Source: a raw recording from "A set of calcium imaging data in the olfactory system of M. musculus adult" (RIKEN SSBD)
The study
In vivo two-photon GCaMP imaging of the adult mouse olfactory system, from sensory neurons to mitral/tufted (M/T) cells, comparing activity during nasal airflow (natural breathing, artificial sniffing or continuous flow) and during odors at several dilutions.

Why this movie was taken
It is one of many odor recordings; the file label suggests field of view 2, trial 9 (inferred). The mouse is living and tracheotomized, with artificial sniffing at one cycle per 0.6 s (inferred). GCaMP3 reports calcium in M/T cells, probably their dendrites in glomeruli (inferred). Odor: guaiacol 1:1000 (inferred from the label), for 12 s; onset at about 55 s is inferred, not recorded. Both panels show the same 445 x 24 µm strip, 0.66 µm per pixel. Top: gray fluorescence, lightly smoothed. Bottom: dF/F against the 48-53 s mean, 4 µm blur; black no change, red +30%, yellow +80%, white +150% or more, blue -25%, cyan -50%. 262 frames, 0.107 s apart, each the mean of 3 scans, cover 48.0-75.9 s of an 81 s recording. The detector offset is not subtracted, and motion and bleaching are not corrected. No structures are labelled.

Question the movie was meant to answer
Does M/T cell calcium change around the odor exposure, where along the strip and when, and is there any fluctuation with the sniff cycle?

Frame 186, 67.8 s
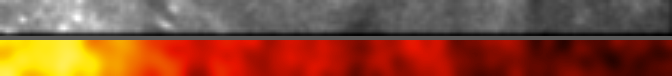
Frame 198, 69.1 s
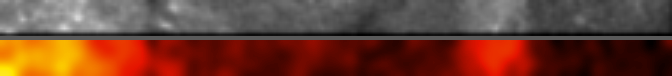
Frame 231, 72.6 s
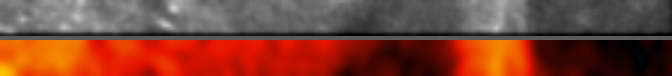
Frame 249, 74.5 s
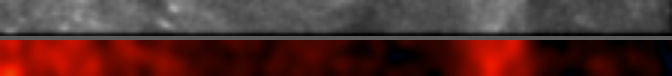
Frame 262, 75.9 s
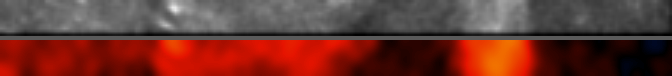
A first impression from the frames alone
One M/T territory excited by guaiacol becomes active again after odor, with larger sniff pulses than before odor. Frames: signal in the band falls to about +9% at 68.0 s, then pulses to +45-50% (68.2 s) and +62% (68.8 s). It stays at +55-69% peaks over a raised floor of about +23-32%, strongest near 71-72 s and still raised at 75.9 s. The sharp flanks persist while both neighbors lie near baseline. Pulse swing is about 36 points against 19 before odor. Known: off-responses running opposite to the odor response occur in mouse M/T dendrites, but these cells were excited by the odor too. Inference: release from lateral inhibition, post-odor gain on airflow input, or residual odor favoring one receptor.

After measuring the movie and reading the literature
Airflow-timed activity returns stronger after odor ends
In four of four recordings from one mouse, when guaiacol ended, one patch of olfactory bulb output dendrites nearly skipped one sniff and then resumed sniff-timed pulses about twice their pre-odor size for at least 7 seconds, while a second patch did so more weakly and three others did not; the cause is untested.

No blank trial, odor detector, airflow trace or axon recording is available here, so the cause of what follows is untested. Everything comes from four trials of one field, one odor and, by inference, one mouse.

Mitral and tufted cells carry the olfactory bulb's output, and their dendrites pulse with each artificial sniff even without odor. The reported band at 305-350 µm does become active again after guaiacol ends. In the main movie it drops to +9% and then cycles between about +29 and +64%, against -7 to +8% before odor, and is still raised at the end. Its sniff swing is 2.24, 2.03, 1.89 and 2.11 times the pre-odor swing in trials 6 to 9, where the pre-odor window compared with itself gives 0.92-1.08.

The band is not alone. The territory at 110-235 µm grows 1.71-1.87 fold. The strongest guaiacol responder grows only 1.14-1.36 fold, and the far end shrinks. So two of five territories change strongly, in four of four trials.

The offset is telling. As the odor ends the band nearly skips one sniff, rising 2-9 points while its neighbor rises 28-34, in all four trials. It then grows over three or four sniffs. Its pulse timing, 22-26 degrees earlier during odor, returns to within 6-11 degrees of the pre-odor value. Between territories, the post-odor swing follows the pre-odor airflow swing (r 0.94-0.97) and not the mean odor response (0.03-0.15), and this survives removing either responsive territory. I infer an after-effect on airflow-driven activity, about 60% likely, through release from inhibition or changed sensory drive.

Several measurements go against a stronger claim. The growth is unequal, so it is no scaled copy of the airflow map. Inside the band, the swing map fits the odor swing as well as the airflow swing. The far left end has its own slow tail, so the mean map fits less well (0.53-0.69). Relative to current brightness, pulses grow only 1.20-1.37 fold, or up to 1.58 on the colour-panel scale, so a nonlinear indicator may explain much of their size. The neighbor's timing stays 8-13 degrees early, and residual guaiacol remains a serious rival (about 25%).

Drift is at most half a display pixel and no frames repeat; averaging three scans blunts peaks equally before and after. The source record has no text, and the likely paper was not readable. The nearest paper opened, PMC13066794, reports lasting off-responses in mitral/tufted glomeruli. What is left as new is that odor-excited, airflow-responsive territories also show one.

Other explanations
1. Residual guaiacol on a sensitive receptor (about 25%). For: slow decay; weak odor may shift phase later and favor few glomeruli; B's phase stays early; within-D maps fit odor swing as well as airflow swing. Against: D nearly skips a sniff and falls to +5-9% (colour panel) before rising; phase back near the airflow value; C near baseline. Needs an odor detector; not available.
2. Larger nasal flow after the valve closes (about 8%). For: the two territories with the largest airflow response grow most. Against: E falls to 0.74-0.81 and C grows only 1.14-1.36; growth takes several sniffs. Flow was not recorded.
3. GCaMP3 slow decay or supralinearity alone (about 5% for the reactivation; a likely contributor to pulse size). Against: D's fall and second rise.
4. Motion, focus, bleaching, splicing or display (under 2%): small drift, opposite behavior of neighbors, four repeats.
5. Pre-odor activity lowered by an earlier event: not testable, since the files begin at 48 s.

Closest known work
Nearest opened: PMC13066794 (passages): M/T glomerular dendrites in awake mice; OFF responses last many seconds, are anticorrelated with ON responses and may reflect release from odor-evoked inhibition. Same: tissue, lasting glomerulus-specific after-response. Differs, and left as new: D and B are strongly excited by the odor too, where that paper finds ON and OFF ensembles nearly exclusive; the after-response is tied to sniff phase, to the airflow-responsive territories and to a near-skipped sniff. No such link in the passages read.
PMC13116878 (opened, passages): stable basal glomerular map partly driven by airflow; cites Iwata 2017 for airflow responses in about 50% of glomeruli in axons and 80% in mitral dendrites. No post-odor amplification in the passages read.
PMC6397952 (opened, passages): some M/T cells signal concentration decrements within a sniff. Differs: not a lasting change.
PMC3578271 (opened, passages): OFF responses in 2% of glomerular regions. Differs: transient, mainly juxtaglomerular cells.
PMC3610170 (opened, passages): apparent offset responses from sniff bursts. Differs: sniff rate here stays 1.67 Hz.
PMC8059884 (opened, passages): glutamate input can decline slowly after odor; supports the presynaptic and residual-odor rivals.
PMC7378796 (opened, passages): sniff-locking; no post-odor gain found.
PMC7318115 opened, no match. Patterson 2013 (afterimage) and Matsumoto 2009 (persistent discharge) were seen only as citations.

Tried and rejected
'One territory only': rejected, B grows too. 'Scaled copy of the airflow map': rejected, growth is unequal between territories. 'Pure gain': weakened by normalizing to brightness. Map test inside D and inside B: does not separate airflow from odor. Map correlation driven only by D or only by B: rejected. Baseline drift as cause of growth: rejected, pre-odor half-to-half ratios 0.92-1.08 in D and B. Motion and splicing rejected. Trial-by-trial sniff frequency estimates drifted over 20 s, so phases were refitted at 1.6667 Hz and compared with C (D minus C: -7 to -3 before, -10 to -8 during, -4 to +2 degrees after). Averaging 3 scans into 0.107 s bins gives about 5.6 samples per sniff: it can blunt peaks but treats pre and post alike, so it cannot make a difference between them; exact latencies are not claimed. Shared baseline division and smoothing enter all maps equally, but shared baseline may raise every map correlation.

